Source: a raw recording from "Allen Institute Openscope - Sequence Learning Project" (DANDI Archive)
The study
Head-fixed mice passively watch three 2 s greyscale natural movie clips (A, B, C) while two-photon microscopy images visual cortical areas. Random-order sessions come before and after training sessions with a fixed A-B-C sequence. The collection was made to ask whether cortical neurons come to predict a learned sequence, and whether this is common to several areas.

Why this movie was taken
It samples a training session, repeats 160-170 of 500, 16 min in, with no earlier training session on record. Awake female mouse 688425, 145 days old, Cux2-CreERT2;Camk2a-tTA;Ai93(TITL-GCaMP6f); primary visual cortex, 180 µm deep. GCaMP6f in upper-layer excitatory neurons brightens when a cell fires. Left: fluorescence, fixed contrast. Right: same field as dF/F over each pixel's median in this clip, 0% black to +44% white; flickering speckle is noise. Clips run back to back: B from -1.2 s, C 0.8, A 2.8, B 4.8, and so on every 2 s. Running speed is 0 throughout. 0-59.32 s, 142 frames (about 0.42 s each, 4 raw frames averaged, which blurs fast events); 1.21 µm per pixel; single plane, motion-corrected, smoothed.

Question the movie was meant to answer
Which cells, if any, change in brightness during the repeated sequence, when, and is there any consistent relation to clips A, B or C?

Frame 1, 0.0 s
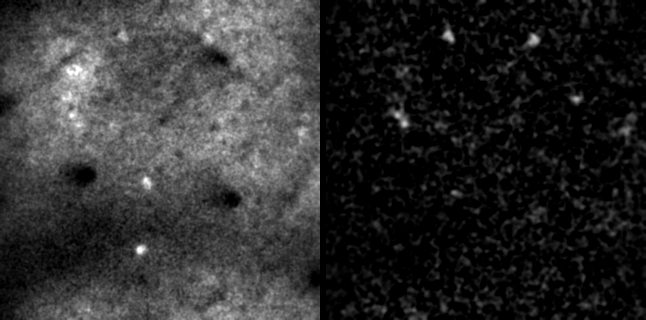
These are upper-layer (layer 2/3) excitatory neurons of mouse primary visual cortex, embedded in a dense mesh of dendrites and axons that also carries GCaMP6f and supplies most of the diffuse fluorescence; the dark round or elongated gaps are probably blood vessels crossing the plane. Thalamic and layer 4 input drives these cells, while recurrent connections, local inhibition and feedback from higher areas shape their output. Spikes admit calcium, and GCaMP6f reports it with a decay of several hundred milliseconds, so each frame also carries a trace of recent firing. In other V1 recordings natural movies recruit only a sparse, variable subset. Repeating A-B-C asks whether cells follow clip content or come to anticipate order.

At 1.2 s into clip B, in a mouse that is not running, activity is sparse. A handful of compact sites are above their own median: two well-separated ones near the top of the field, an adjacent pair below the brightest cluster, and one or two weaker ones toward the opposite side. These are probably somata or thick dendrites that fired recently. The two brightest isolated bodies in the lower half show little or no rise, so their brightness is probably high baseline indicator or calcium, not a current response. One frame cannot tie any site to clip B.

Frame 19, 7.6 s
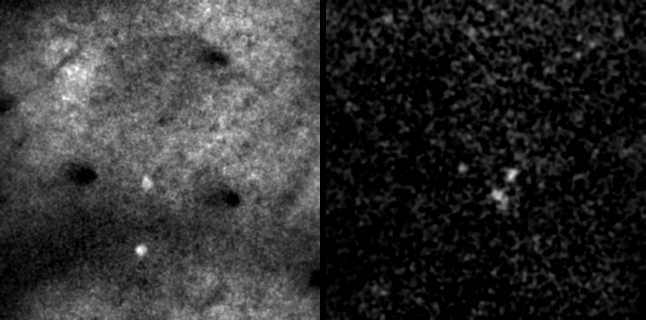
Layer 2/3 is passing activity among small, changing groups of neurons, with no shared population surge. Every site active at 0.0 s has returned to near its median. Several newly active cells appear as rings because GCaMP6f fills the cytoplasm and is largely kept out of the nucleus, so these are somata.

Several repeats align with clip content. The cell beside the upper of the two steadily bright bodies flares 0.5 s into C, stays near baseline through A and B, flares as strongly 0.4 s into the next C and is fading now. The lower cell of the pair active at 0.0 s, 1.2 s into B, rises again 0.7-1.1 s into the next B. Two right-edge neighbours fire 1.2-1.6 s into both Bs, the stronger one more than twice as much the second time. Other bursts have no match yet: a soma beside the brightest cluster peaks 1.4 s into A, a lower-edge cell 0.7 s into B, and the pair active now was silent in the earlier C.

Probably visual drive sets the timing while recurrent input and inhibition decide who crosses threshold. Two matches could still be chance, and they cannot separate content from anticipation.

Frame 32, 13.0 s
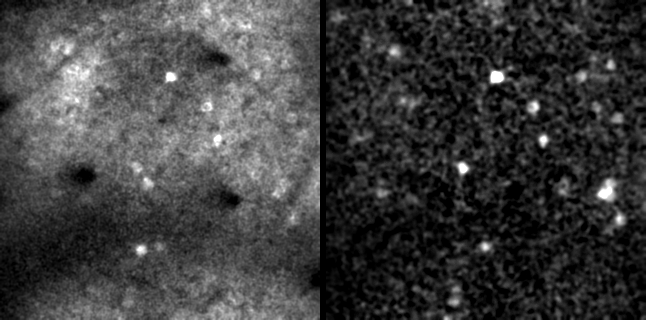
Layer 2/3 moves from sparse, changing groups to its broadest co-activation so far, with a group response in A on the way. The upper-left neuron fires late in C (8.4 s), dips to little more than half at the clip change, then stays strong from 0.5 to 1.3 s into A, so it probably burst twice. At 10.1 s, midway through A, about eight sites are active, led by the soma beside the brightest cluster that peaked at this point of the previous A. The lower-edge cell then repeats its early-B response 0.6 s in and fades over about a second.

At 12.6 s, 1.8 s into B, activity is already spreading, and at 13.0 s, about 0.2 s into C, some sixteen separate sites are active and the diffuse signal is about 6% above its median. A shared input is likely: late B, the change of clip, or arousal without running.

The cell beside the upper steadily bright body is active in a third successive C. It was at baseline one sample earlier, so no anticipatory rise is visible, which strengthens its link to C itself. Another cell, active 1.6 s into the previous C, now fires near C onset, so its timing is not fixed.

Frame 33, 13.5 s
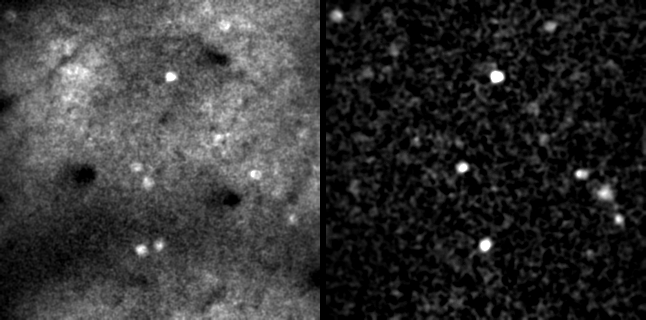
The broad co-activation at C onset breaks up within about half a second, leaving a smaller, brighter set of neurons. The weaker cells toward the upper right return to near baseline, the two cells below the strong upper responder lose most of their signal, and the neuropil between cells dims. That loss fits GCaMP6f decay after a short burst, so the shared input was probably brief, with inhibition perhaps helping to end it.

Other cells are newly or further recruited 0.7 s into C. The cell beside the lower steadily bright body climbs from weak to strong, and a silent cell next to the right-edge group switches on; both must have fired since the last frame. Recruitment is therefore staggered, as expected if neurons follow different moments of the clip, though spontaneous firing could also do this.

The cell beside the upper steadily bright body stays strong, now overlapping its timing in earlier C clips. Sustained C drive becomes more plausible, but its early start still leaves anticipation open.

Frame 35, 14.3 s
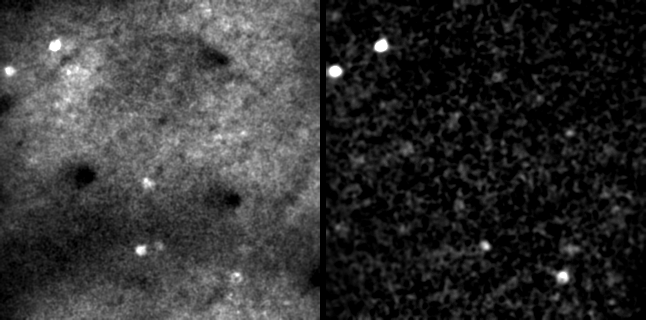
Activity in layer 2/3 turns over almost completely during the second half of clip C, as one small group falls silent and another fires. The right-edge group is back near baseline by 13.9 s, while the strong upper responder fades in steps, as expected if a larger calcium load takes longer to clear. A cell at the upper-left edge is already bright 1.1 s into C and stronger at 1.5 s, so it probably fired over several hundred milliseconds. Its upper-left neighbour and a lower ring-shaped soma switch on only by 1.5 s. That neighbour lies exactly where a neuron fired 1.6 s into the previous C, so this is a second match to late C.

The cell beside the upper steadily bright body drops most of the way to baseline by 1.1 s, so its signal fits early C and sustained drive now looks unlikely. Such handover would follow if cells prefer different moments of the clip, with visual input probably setting the pace, but spontaneous firing remains possible.

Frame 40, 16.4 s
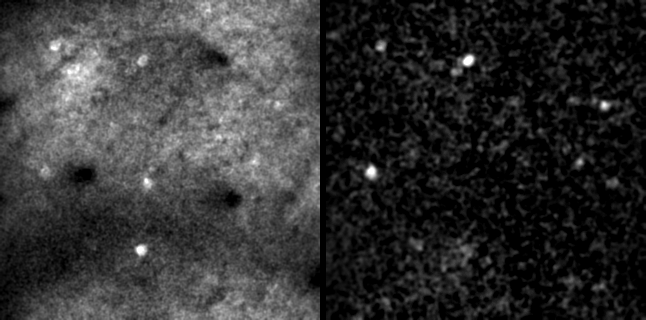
Layer 2/3 thins out across the C-to-A change, then recruits a new group late in A. At 14.7 s, 1.9 s into C, seven sites are active, yet by 15.1 s, 0.3 s into A, four remain and no new broad co-activation appears, so a clip change alone probably does not explain the shared burst at 13.0 s; C content, late-B drive or a brief state change remain possible.

An elongated site, probably a soma with a process or two neighbours, flares 1.9 s into C, has halved by 15.1 s and is gone by 15.6 s, consistent with a brief burst. The upper-left edge cell falls almost to baseline by 15.6 s, but its neighbour declines slowly and is still raised at 16.4 s, longer than one GCaMP6f decay, suggesting continued firing. It has now been active from late C into A in two repeats, though this time it is stronger before the change.

By 1.6 s into A, an upper-central soma, a cell beside the left vessel and a weaker cell toward the right edge have newly fired, and a cell near the right vessel stays moderately active. Late-A drive is possible, but needs repeats.

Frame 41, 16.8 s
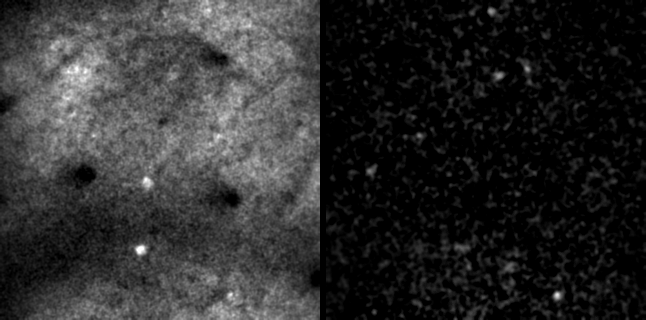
Layer 2/3 falls almost silent as A gives way to B: the late-A group switches off together, and only a few cells replace it. The upper-central soma drops from one of the strongest signals to near its median in one sample, its weaker neighbour and the right-edge cell fade too, and the cell beside the left vessel keeps only a faint remnant. This suggests short bursts that had ended by about 16.4 s, with calcium then cleared and perhaps inhibition preventing more spikes. So steep a fall is within the usual range for cells in this recording, so tissue movement need not be invoked. The upper-left neuron is also back at baseline, so its firing did not extend into B.

A cell in the lower right part of the field newly fires, while a few upper sites rise weakly. This sample straddles the change, so late A and B onset cannot be separated. Neuropil shows no surge, further evidence that a clip change alone does not trigger broad co-activation.

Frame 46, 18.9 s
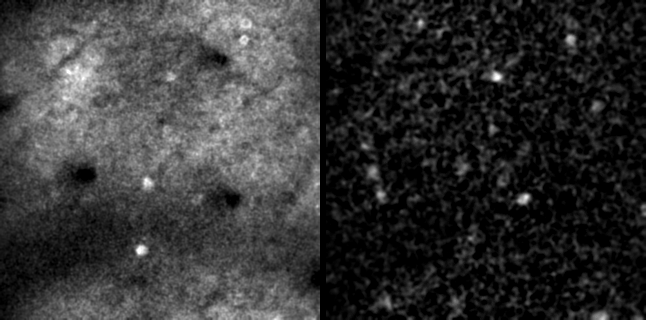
Layer 2/3 stays almost silent through clip B, then many separated neurons light up together as C begins, the second broad co-activation sampled near C onset. Within B, activity passes between brief, local responses: an upper right soma and a lower left pair flare 0.9 s in and are back near baseline by 1.3 s, then a ring-shaped neighbour of that soma fires strongly at 1.7 s and is already fading now. The lower-edge cell that fired early in the two previous Bs stays silent, so its drive is not reliable.

At 18.9 s, about 0.1 s into C, a cell between the upper steadily bright body and the right vessel and several weaker sites rise, with diffuse neuropil signal. The strongest riser was the dominant responder at the previous C onset (13.0 s), and is a different cell from the upper-central soma that fired late in A. The early-C cell is just beginning to rise. The return of the same neuron favours something tied to the B-to-C change or early C over arousal alone, though the rest of the group differs. Because the rise is so early, late-B drive or anticipation also fits, and frame averaging blurs its start. The cell beside the left vessel probably also fired late in A, so it is not exclusive to C.

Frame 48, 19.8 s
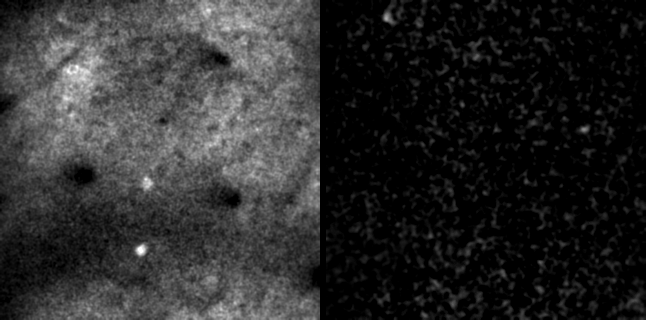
Layer 2/3 repeats the course it took in the previous C: a broad, weak co-activation at clip onset narrows to a few strong responders, then fades. By 19.4 s, 0.6 s into C, the left pair and the cell beside the right vessel are near baseline, while the upper-central cell active at 13.0 s and a soma near the top edge brighten, so these two kept firing or fired again.

The cell beside the upper steadily bright body, only faintly raised at 18.9 s, is now strong, and by 19.8 s, 1.0 s into C, it is near baseline. This is its fourth successive C, with an early-C peak and silence by about 1 s as before. Because it peaks after onset, C content looks more likely than pure anticipation, but fixed order still leaves both open.

At 19.8 s neuropil is low and only two or three weak sites remain, including one newly raised toward the right. The losses fit ordinary GCaMP6f decay once firing stops, perhaps because inhibition ended the bursts.

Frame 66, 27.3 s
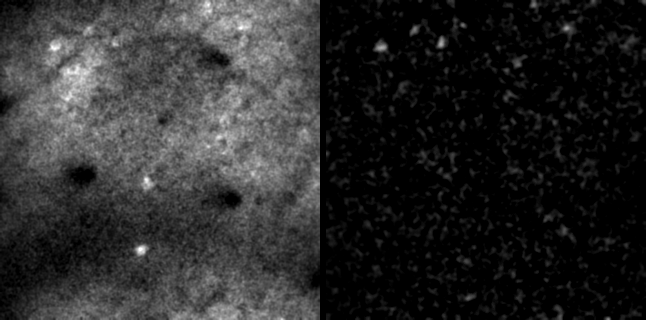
Layer 2/3 again hands activity between small groups, and several of them recur at their earlier clip times. The upper-left edge cell rises weakly late in C, and a left-side cell fires 0.2 s into A (21.0 s). The upper-left A cell stays near baseline in this A, a failure. In B, the lower-edge cell and the cell below the brightest cluster fire 0.8 s in, as they did in the earlier B at 5.5 s.

As B gives way to C (24.8 s) the ring-shaped soma of the previous late B fires again and a soma beside the right vessel rises, while the early-C cell is still at baseline. At 25.2 s, 0.4 s into C, the early-C cell fires for its fifth successive C together with the upper-central and top-edge cells that joined it in the previous C. That return of the same small group fits early-C drive better than anticipation, and it needs no neuropil surge.

Later in C the soma beside the right vessel fires again, alongside an upper-left soma that also fired late in A and so is not selective for C. The edge cell joins at 26.5 s. Now the upper-left A cell is moderately active 0.5 s into A.

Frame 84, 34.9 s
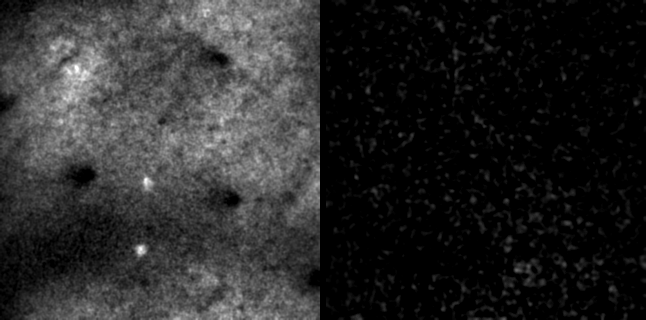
Layer 2/3 stays sparse, with a few strong, isolated responses, and is nearly silent again as A gives way to B. The upper-left A cell strengthens to 1.4 s into A (28.2 s), joined by the mid-A soma beside the brightest cluster, and is low by 28.6 s. It then flares out of place 1.9 s into B, so it is not exclusive to A, before firing at full strength from 0.4 to 1.3 s into the next A. With its responses at 9.3 and 28.2 s it remains the best candidate for A-related drive. The two cells that usually fire early in B show little or nothing in this B.

A soma beside the right vessel, the one strong at 26.1 s, starts late in B and is strongest 0.3 s into C, after a weak signal late in A. The top-edge cell fires with it, but the early-C cell manages only a faint rise, so even reliable cells vary in gain. A right-edge cell is faintly raised from late A into B.

No broad somatic burst appears 0.3 s into C. Instead, diffuse signal rises 1.6 s in with few somata, suggesting neuropil input or a state change; C onset therefore does not reliably trigger broad co-activation. The upper-left edge cell follows at the change to A.

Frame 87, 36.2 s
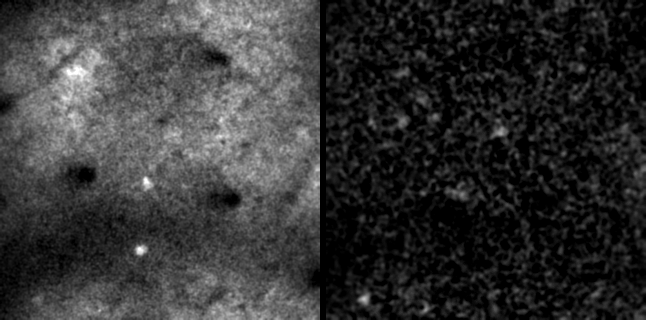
Layer 2/3 leaves the silence at B onset through a rapid handover between individual cells. The lower-edge cell flares 0.5 s into B and is already weaker at 1.0 s, when the cell below the brightest cluster and a cell at the right margin fire strongly. By 1.4 s they have collapsed to faint remnants, and a different lower-left cell is weakly active. The strong cells probably fired brief bursts followed by GCaMP6f decay.

All three repeat earlier B timing. The lower-edge cell fired 0.6-0.8 s into three earlier Bs, the cell below the brightest cluster about 1 s into three, and the right-margin cell 1.2 s into one, at 24.0 s. None is the upper-left A cell, so A preference is not weakened here. The lower-edge cell leading the cell below the cluster, as before, suggests that successive moments of B drive different neurons, though each also skipped at least one B.

At 1.4 s into B, diffuse signal and several upper-field sites rise weakly together, 0.6 s before C. Neuropil input, late-B drive, arousal or anticipation could explain this; C itself cannot.

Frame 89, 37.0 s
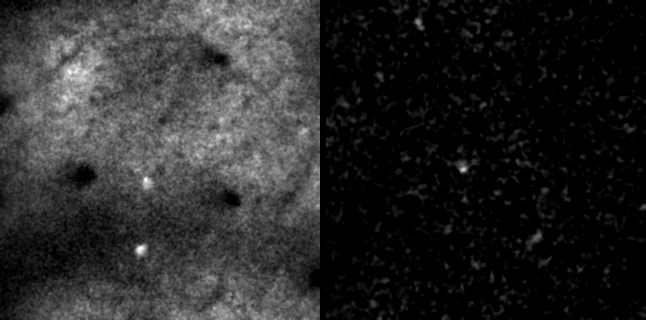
Layer 2/3 does not carry its weak, diffuse late-B activity into C: the shared signal falls in two steps and is lowest at 37.0 s, 0.2 s after C begins. This argues against a population ramp anticipating C and again shows that C onset does not reliably trigger broad co-activation.

The lower-left cell is already near baseline by 36.6 s. A central site fades as two neighbours become weakly active in a line with it, perhaps adjacent cells or a stretch of dendrite; all three are gone by 37.0 s.

The early-C cell beside the upper steadily bright body now rises from baseline to the strongest signal, while the top-edge cell that accompanied it in earlier Cs and a site below the right vessel are weaker. Its link to C gains support without a population surge. The rise fits a fast visual response, but averaging cannot exclude firing just before the change.

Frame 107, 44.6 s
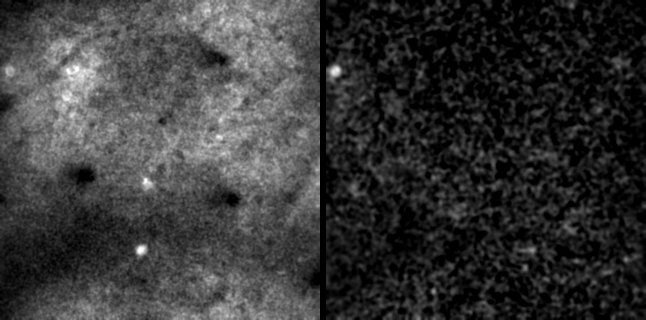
Layer 2/3 keeps switching between near-silence and a few strong cells, and several reappear at familiar clip times. Little stands out late in C, then the upper-left A cell starts 0.3 s into A, is very strong from 0.7 to 1.2 s and is back at baseline as B begins: a third successive A response, which supports A drive despite its one late-B burst. In B the lower-edge cell again flares at 0.4-0.8 s, with an upper-left cell that had fired at this time of earlier Bs.

The upper-central soma is active 0.8-1.3 s into B, fades by half, then is much stronger 0.5 s into C, so it fired again across the change; it follows parts of both clips, or anticipation contributes. The early-C cell returns at exactly its 37.0 s position and similar strength, having been near baseline between the two responses, favouring early-C drive.

Now, 1.8 s into C, the upper-left edge cell is bright, repeating its late-C responses, though it was faintly up at B onset. Diffuse signal also rises with few somata, as late in the C before last. Dim and bright tissue gain similar amounts of light, so out-of-focus or stray light is as plausible here as local neuropil input.

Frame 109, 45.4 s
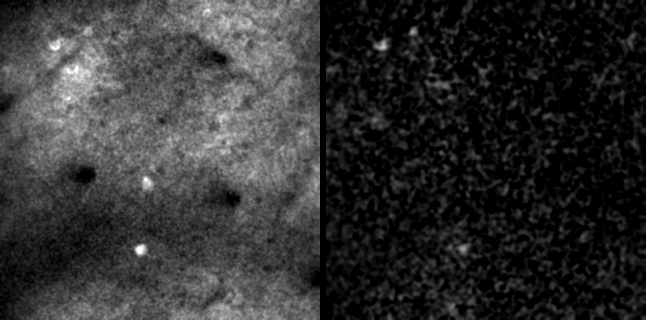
Layer 2/3 passes from a late-C response to a small early-A group, again without a population surge at the clip change. The upper-left edge cell is near its median by 45.0 s, 0.2 s into A, so its firing did not visibly persist across the change. Two other compact sites appear then and have largely faded by 45.4 s, probably after brief bursts. The one on the left fired at this same early moment of A at 15.1 and 21.0 s, so it is probably another neuron driven at A onset; the one toward the upper right lacks such a record.

By 0.6 s into A, the upper-left ring-shaped soma linked to A and a weaker neighbour have switched on from baseline, its fourth successive A response. Its rise after A onset favours visual drive over anticipation here, and its moderate strength again points to variable gain. The lower steadily bright body rises slightly, which could be weak firing or movement. Diffuse signal falls as A begins, so the late-C rise was not a lasting build-up toward A.

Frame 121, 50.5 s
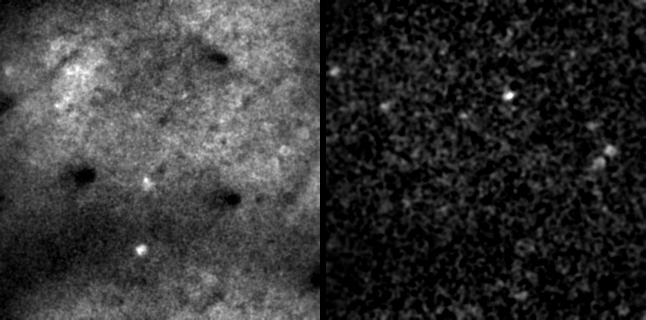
Layer 2/3 lets one A response recur, then passes through B and C cells that keep their usual times into a mixed late-C rise. The upper-left A cell drops to baseline 1.1 s into A and fires again, more strongly, at 1.5 s, so it burst twice. A cell near the right vessel fires between these bursts, as it did late in A at 16.0-16.4 s.

The lower-edge cell flares 0.7 s into B, with the cell below the brightest cluster, strengthening their link to early B. At 1.2 s into B the upper-central soma and a lower one fire; the first had fired 0.8-1.3 s into the previous B as well. At 49.2 s, 0.4 s into C, the early-C cell fires together with the top-edge and upper-central cells and the soma beside the right vessel. Nearly the same group fired at this moment of C at 25.2 s, so it is a recurring early-C group, silent in the last sample of B.

Now, 1.7 s into C, the upper-left edge cell is active again, alongside a strong compact site that fired late in C at 20.6 and 26.5 s, and a pair near the right edge. Diffuse signal rises late in C once more, suggesting repeated input, though it is too unspecific to identify its source.

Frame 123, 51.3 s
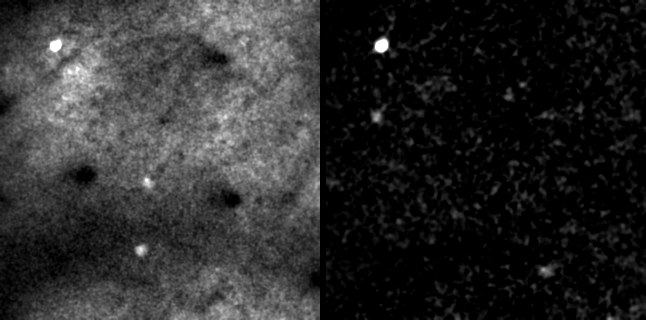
Layer 2/3 clears its late-C activity and then recruits one A-linked neuron very strongly. At 50.9 s, 0.1 s into A, the strong compact site and the upper-left edge cell persist, while the right-edge pair has mostly faded. By 51.3 s only a faint remnant of the compact site remains, as expected from calcium clearing after bursts that began in C.

The upper-left A cell goes from baseline at 50.9 s to about 50% above baseline 0.5 s into A, at the display ceiling, so it probably fired a dense burst between samples. This is its fifth successive A response, and silence just after the change favours visual drive over anticipatory firing. Fixed order still cannot rule out a sequence effect. The left-side cell seen at A onset in three earlier repeats also fires, weakly, with one in the lower right.

Diffuse signal falls again as A begins, while the response in the A cell is large and strictly local.

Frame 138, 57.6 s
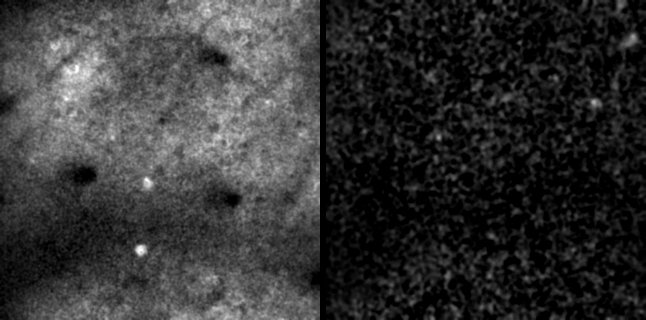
Layer 2/3 sustains one strong A response, then passes through familiar B cells into a C where the best clip-linked cells respond weakly or fail. The upper-left A cell remains very bright to 1.8 s into A, so it kept firing, alongside the cell near the right vessel, which has now fired in the second half of A in three repeats. Both are near baseline 0.6 s into B. The lower-edge cell is then active, its seventh response of this kind, with a neighbour, and the cell below the brightest cluster follows at 1.0 s.

At 54.7 s a soma near, but distinct from, the upper-central cell fires strongly as B ends, before C can have contributed much. Within C the early-C cell shows only a faint rise, its early-C partners are silent and the upper-left edge cell is missing, although a compact site linked to late C and the diffuse signal do rise as C ends.

Now, 0.8 s into A, the A-linked cell is near baseline after five successive responses. Its timing has ranged from 0.3 to 1.5 s, so a late response is still possible; changing inhibition or state could delay or gate its drive. Two weak right-side cells are active, at a moment when both have fired in earlier As.

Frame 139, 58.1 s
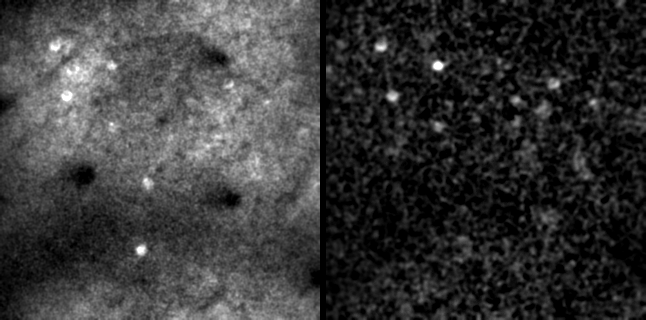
Layer 2/3 breaks its quiet in mid-A: several separate neurons fire within one sample, 1.3 s into the clip. Three upper-left somata, all at or near baseline 0.4 s earlier, are now clearly raised, and the most compact is far the strongest. They also brighten in raw fluorescence, one as a ring, so these are probably somatic bursts. A soma below the upper right vessel and a few fainter sites join them, with a weak patchy rise around them that could be neuropil input. Of the earlier right-side sites, the uppermost has faded and another persists.

This is a return of known A cells. The strongest is the mid-A soma that fired at the same moment of A at 4.2, 10.1 and 28.2 s, and a weaker soma below it was also active at 10.1 s. The ring is the A-linked cell, so its apparent failure was a late and weaker response, its sixth successive A. Visual drive at this moment of A is therefore the best explanation for the shared firing, with arousal or recurrent excitation perhaps setting how many cells join. Shared recruitment falls here well away from any clip change, so it is not specific to C onset.

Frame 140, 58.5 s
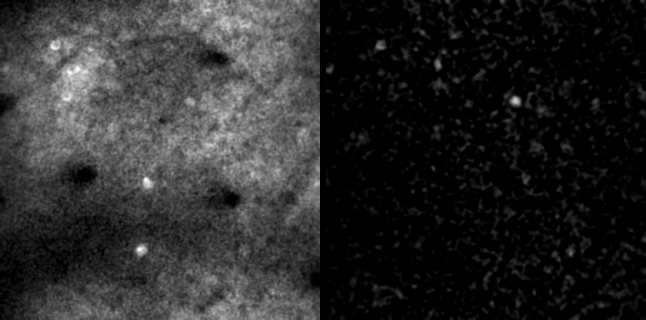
Layer 2/3 ends its mid-A co-activation within one sample, leaving a single strong neuron 1.7 s into A. The mid-A soma, far the strongest at 58.1 s, has lost about two thirds of its signal, another upper-left soma is back at baseline, and the A-linked cell keeps most of its modest response. The sites nearer the upper right vessel have also largely faded. Brief bursts followed by GCaMP6f decay, perhaps cut short by inhibition, explain this. The diffuse signal also drops field-wide and the lower steadily bright body dims, so slight axial movement may exaggerate the losses.

One central soma goes the other way, from weak to strongest, so it probably fired again after the group. It is not the upper-central soma active 1.6 s into A at 16.4 s, and no earlier response of its own stands out, so one event cannot tie it to late A. The persistence of the A-linked cell fits a delayed, weak version of its usual response.

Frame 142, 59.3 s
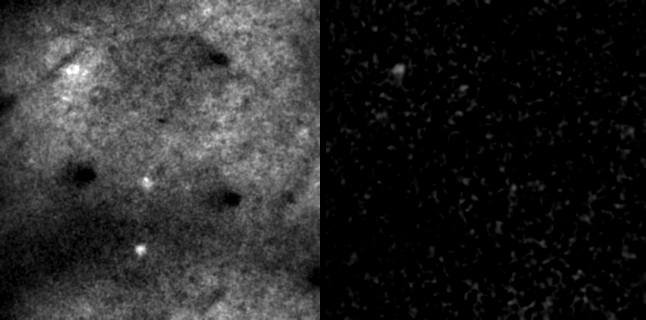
Layer 2/3 again goes nearly silent as A gives way to B, and only one or two cells replace the late-A response. The central soma leaves a faint remnant 0.1 s into B and is close to baseline by 0.5 s, so its late-A burst did not visibly continue. A cell below the left vessel is raised just after the change and gone one sample later, too early to separate late-A drive from B onset. Within the brightest upper-left cluster, a site strengthens modestly by 0.5 s.

The lower-edge B cell shows only a trace at 0.5 s; one sample at the start of its usual window cannot count as a failure. Overall, a few neurons fire repeatedly early in B, early in C, late in C and in mid-A, with strength that varies from repeat to repeat. That is best explained by visual drive of variable gain, within otherwise changing activity. Fixed order leaves clip content and learned sequence inseparable in this passage.

